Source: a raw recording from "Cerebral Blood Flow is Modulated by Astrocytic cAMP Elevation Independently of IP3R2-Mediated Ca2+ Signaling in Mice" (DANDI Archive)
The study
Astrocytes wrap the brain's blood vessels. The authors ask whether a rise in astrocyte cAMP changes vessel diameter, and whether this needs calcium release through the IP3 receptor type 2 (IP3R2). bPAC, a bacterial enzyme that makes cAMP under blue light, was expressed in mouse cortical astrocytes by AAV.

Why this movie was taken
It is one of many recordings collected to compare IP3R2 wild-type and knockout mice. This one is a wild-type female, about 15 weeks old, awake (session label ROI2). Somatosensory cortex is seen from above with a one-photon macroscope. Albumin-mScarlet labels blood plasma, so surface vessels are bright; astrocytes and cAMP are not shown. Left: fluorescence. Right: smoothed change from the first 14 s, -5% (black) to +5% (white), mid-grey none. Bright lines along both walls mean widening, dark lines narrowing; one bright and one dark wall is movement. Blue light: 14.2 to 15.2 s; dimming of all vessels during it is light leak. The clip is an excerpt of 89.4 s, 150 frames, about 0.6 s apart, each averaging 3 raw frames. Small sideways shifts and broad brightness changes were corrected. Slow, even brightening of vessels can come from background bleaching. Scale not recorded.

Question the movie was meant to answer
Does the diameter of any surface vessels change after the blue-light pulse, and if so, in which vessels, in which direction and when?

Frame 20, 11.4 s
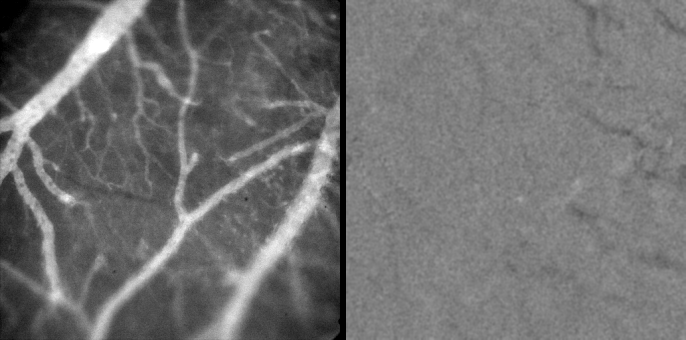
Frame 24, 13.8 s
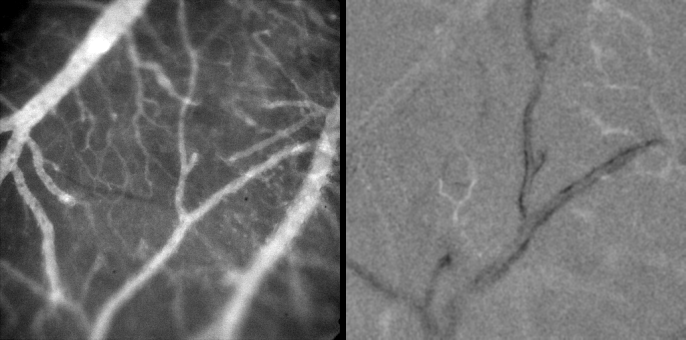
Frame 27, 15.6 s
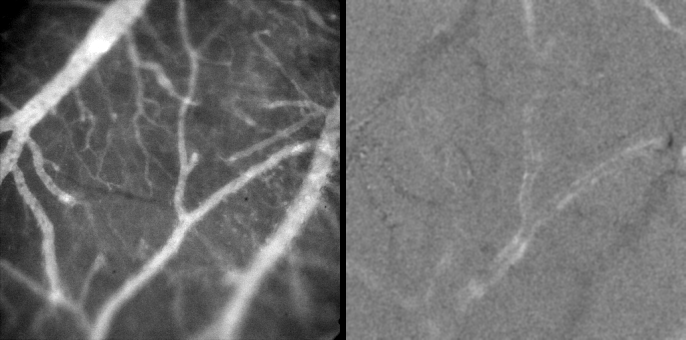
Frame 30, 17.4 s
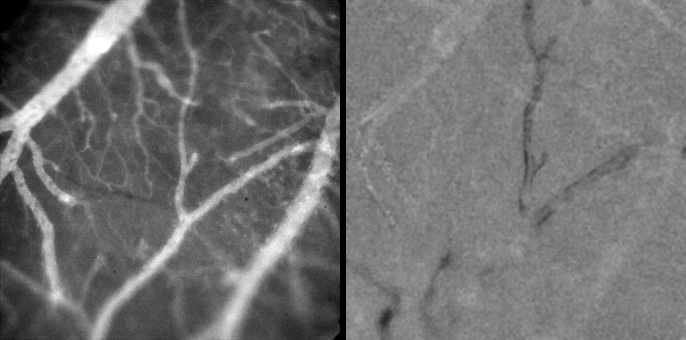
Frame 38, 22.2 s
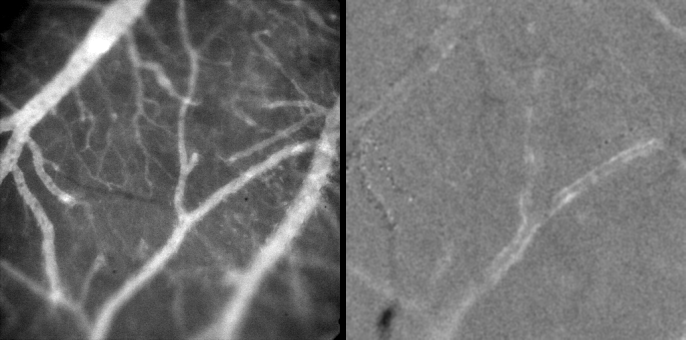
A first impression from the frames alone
A repeated sequence accompanies the large dilations, and a smaller version occurs before the light. At 11.4 s unpaired dark patches appear around the right trunk. The artery then widens at 12.0-12.6 s, fine vessels beside the trunk brighten at 12.6-13.2 s, and the whole tree narrows by 13.8 s. Much the same order returns, larger, at 40.8-44.4 s and 72-77 s. The 66-68 s event shares the widening and then the fine-vessel brightening at the fall, but its early part is less clean. The order varies too: near 73.8 s the fine vessels also brighten before the peak. Such a recurring composite suggests one shared event, perhaps a body movement with a pressure or arousal change. The pre-light version argues that the pulse did not create the sequence, though astrocyte cAMP could still have enlarged it. In awake mice small movements are known to drive much arterial activity.

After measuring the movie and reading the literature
Other vessels dim during some artery dilations
In one awake mouse, four artery dilations, one of them before the light pulse, came with a brief dimming and re-brightening of other surface vessels, but the order varied, a blind check in the other movies mostly failed, and the cause is untested.

What failed or could not be tested comes first. There is no record of the animal's behaviour, no depth information, and no light-free movie. In the five other movies, pixels that dimmed in one chosen event were tested on all other dilations; they dimmed strongly at only 4 of 61, about the background rate. The finding therefore stands for one movie, with limited support elsewhere.

In that movie it is real. The artery widens by 6% at 12 s and by 14-18% near 42, 67 and 75 s, and undershoots after each. At four events, one before the light, patches far from the artery darken 4 to 13 robust deviations below their own surroundings. Pixels chosen at 40.8 s alone also dimmed at 12.0, 66.6 and 75.0 s, and at none of the seven other tested dilations, though 18% of all windows also passed.

Two parts of the reader's account need narrowing. The composite joins three of the five largest dilations, not all: those at 16.2 and 22.8 s lack it. And there is no fixed order: patches lead the artery in one event, start with it in two and trail it in one. Fine vessels brighten at or after the artery peak in three of four, but first dim in most, so patches and fine vessels look like one dim-then-refill response. Fine-vessel brightening also occurs at other times.

Did the animal move? Displacement recovered from one sensor mark correlates with dilation in four of six movies. In the main movie a second mark agrees poorly, and a displacement at 57.6 s brings no composite. Movement or arousal is plausible, not shown.

In 412, 428 and 431, vessels crossing the artery darken by eye, some before light; only one strong pre-light case, in knockout 428 at 3.0 s, survives the held-out test. So the pulse is not required to start such an event. Whether cAMP enlarged later ones is open.

Could processing make this? Broad-brightness correction darkens tissue around widening arteries and may inflate the negative correlations, but not the distant ring-contrast drops. Averaging to 0.6 s blurs the order. The excerpt holds one pulse and 14 s before it, and that baseline includes the first event. Sideways registration could leave small errors, and axial focus is unmeasured.

The nearest paper opened, PMC11931294, reports early meningeal and draining-vein blood loss with arterial increase at locomotion onset; PMC4181491 reports dural constriction with pial dilation. Only the overshoot in one movie would be new. The source paper could not be read. Raw frames, behaviour traces and depth-resolved imaging would decide it.

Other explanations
(1) Focus or residual displacement changing out-of-focus vessels, about 0.25. For: displacement near 3 of 4 events; patches lack a paired bright wall. Against: 57.6 s has displacement in both spots and no patches; patches overshoot. Axial motion unmeasured.
(2) Ordinary vasomotion with differing phase between vessels, about 0.2. For: the artery oscillates all along; held-out correlations are negative in all 6 movies without discrete dark events in most. Against: in the main movie the patches are sparse and large.
(3) Broad-brightness correction darkening the surround of a widening artery, about 0.1 as sole cause. Clear near arteries and in distant tissue (r about -0.7); it may inflate the held-out correlations. Against: far patches in ring contrast stay flat at 22.8 s.
(4) Astrocyte cAMP created the sequence: unlikely, since 1 of 4 events precedes light. cAMP enlarging it cannot be judged from one pre-light event.

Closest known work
Nearest opened: PMC11931294 (passages read), Eyre et al. 2025. Awake mice, thinned skull: at locomotion onset total hemoglobin falls early in draining and meningeal veins while the artery rises; meningeal signal did not exceed baseline. Same: opposite sign in superficial vessels and arteries. Differs: here a plasma label, no locomotion trace, no identified dura, and some dimmed vessels overshoot. Left as new: only that overshoot, in one movie.
PMC4181491 (opened, abstract), Gao & Drew 2014: most dural vessels constrict in locomotion (-11.2%) while pial arteries dilate (19.7%). Same pairing; depth-resolved there, not here.
PMC8802326 (opened, passages), Zhang et al. 2022: fidgets, twitches and whisking drive spontaneous arterial dilation; no dimming of other vessels in the passages read.
PMC4764666 (Gao & Drew 2016): could not be opened.

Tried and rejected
First version counted repetition in other movies by eye (3 of 5); the held-out test did not bear this out (4 of 61), so the claim is narrowed. 412WT, which looked convincing, gave 0 of 9; its test pixels may differ from the vessels dark before light.
Movement from one sensor spot: the second spot agrees poorly in main (0.27, 0.30); agreement elsewhere 0.14-0.75. Two further spots could not be tracked.
Whole-field correlation maps: contaminated by halos. Split-half pixel selection: negative r (-0.17 to -0.78) but no usable null. Crossing-vessel FWHM: too coarse, one segment failed. Tile displacement: mixed with dilation itself.
Corrected: fine line A peaks at 12.6 s, not 13.2-13.8 s, and at 43.2 s. No repeated consecutive frames.

